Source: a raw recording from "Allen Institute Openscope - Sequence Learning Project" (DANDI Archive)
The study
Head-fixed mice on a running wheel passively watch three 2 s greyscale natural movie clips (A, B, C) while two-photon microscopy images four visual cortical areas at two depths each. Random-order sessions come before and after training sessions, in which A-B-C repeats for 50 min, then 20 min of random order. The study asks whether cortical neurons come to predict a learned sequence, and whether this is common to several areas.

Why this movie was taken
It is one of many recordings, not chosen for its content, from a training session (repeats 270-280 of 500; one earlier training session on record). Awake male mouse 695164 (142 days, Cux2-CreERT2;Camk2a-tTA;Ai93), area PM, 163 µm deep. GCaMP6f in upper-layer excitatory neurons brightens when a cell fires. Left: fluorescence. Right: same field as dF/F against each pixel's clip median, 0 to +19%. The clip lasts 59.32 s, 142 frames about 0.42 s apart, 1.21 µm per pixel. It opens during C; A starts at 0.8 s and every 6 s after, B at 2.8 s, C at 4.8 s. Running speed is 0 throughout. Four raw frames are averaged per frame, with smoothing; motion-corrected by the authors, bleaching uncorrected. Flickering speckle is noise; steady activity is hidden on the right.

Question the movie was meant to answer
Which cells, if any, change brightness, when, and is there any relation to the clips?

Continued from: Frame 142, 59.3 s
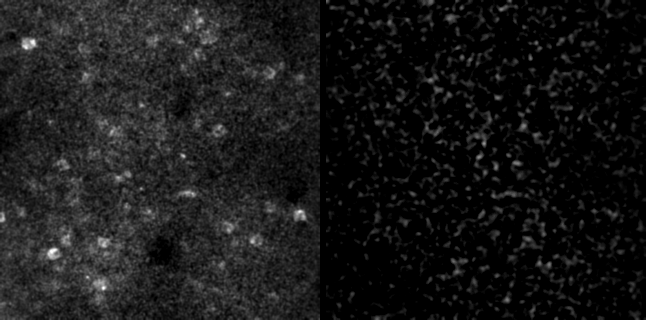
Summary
Upper-layer excitatory neurons in PM receive visual and internally generated input. When they spike, calcium enters and GCaMP6f brightens, then fades within about a second. In this stationary mouse, firing was sparse: one or a few cells burst briefly while most stayed near baseline. Four neurons fired from 2.9 to 4.2 s during B, then different small groups took turns through C (5.0 to 6.7 s). A top neuron and its surrounding dendrites lit up at 7.6 s. Later bursts were scattered: a lower-right cell at 15.1 s, a top-cluster cell at 24.4 s, another lower-right cell at 33.2 s, a left-side cell at 37.0 s. The first B cell recurred at 19.8, 22.3, 24.0, 28.2, 34.1, 40.4 and 52.2 s, and a central-right cell at 5.0, 22.7 to 25.7, 37.0 and 52.6 s. Near-silent stretches lay between, as at 27.3 and 45.9 s. Faint field-wide rises, as at 34.9 s, are probably mostly neuropil, since resting cells barely changed. By 59.3 s the population was again at baseline. I saw no population-wide synchronous burst and no steady build-up across the minute.

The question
Partly. The movie clearly shows which cells change brightness and when, but their relation to the clips stays uncertain. The best hint is the first B cell, active 1.3 to 1.6 s into B in six of ten cycles (4.2, 22.3, 28.2, 34.1, 40.4 and 52.2 s). It was quiet there in the others and also fired in A (19.8 s) and late C (24.0 s). None of the 141 possible shifts of its trace against the clips gave as strong a match to that window, but the window was chosen after the fact; allowing any moment of the cycle, about four shifts in ten did as well. In a clip of the same field the next day it showed no late-B activity. There, a lower-left neuron that in this minute fired only at 58.5 s, in B, fired within 0.8 s of A's onset in nine of ten cycles, and after about half of the A clips in random order the day after. Such a reliable response is what no cell shows here. Two sites near the start of C (central-right cell; bottom-edge structure at 29.0, 34.9, weakly 40.8 and 58.9 s) did no better than chance. No cell reliably rose before a switch, and bursts at 13.0, 37.0 and 45.0 s could not be timed finely enough. Ten cycles cannot establish tuning or prediction.

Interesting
1. Several of the largest relative rises came from neurons barely visible at rest (left-side at 7.2, 12.2 and 45.0 s, three different cells). They may have low resting calcium or indicator expression; dividing by a small baseline also exaggerates them. The observation is fairly sure, the cause is not. Inferring spikes across the whole session, with an independent measure of expression, would test this.

2. The bottom-edge structure, nearly hidden at rest, burst repeatedly at one spot: 29.0, 33.2 and 34.9 s, more weakly at 58.1 and 58.9 s. It kept the same compact size, smaller than most somata. It could be a grazed soma or a dendrite; real transients are very likely, its identity open. A z-stack and faster volumetric imaging would help.

3. Diffuse lower-left haze rose near 13, 27 to 28, 30.7, 42 to 43 and 58 s, three times around the C-to-A switch. It could mark shared local input, but out-of-focus cells remain possible and the timing may be chance, so confidence is low. Imaging presynaptic axons with a differently coloured indicator, and averaging by clip time, would test this.

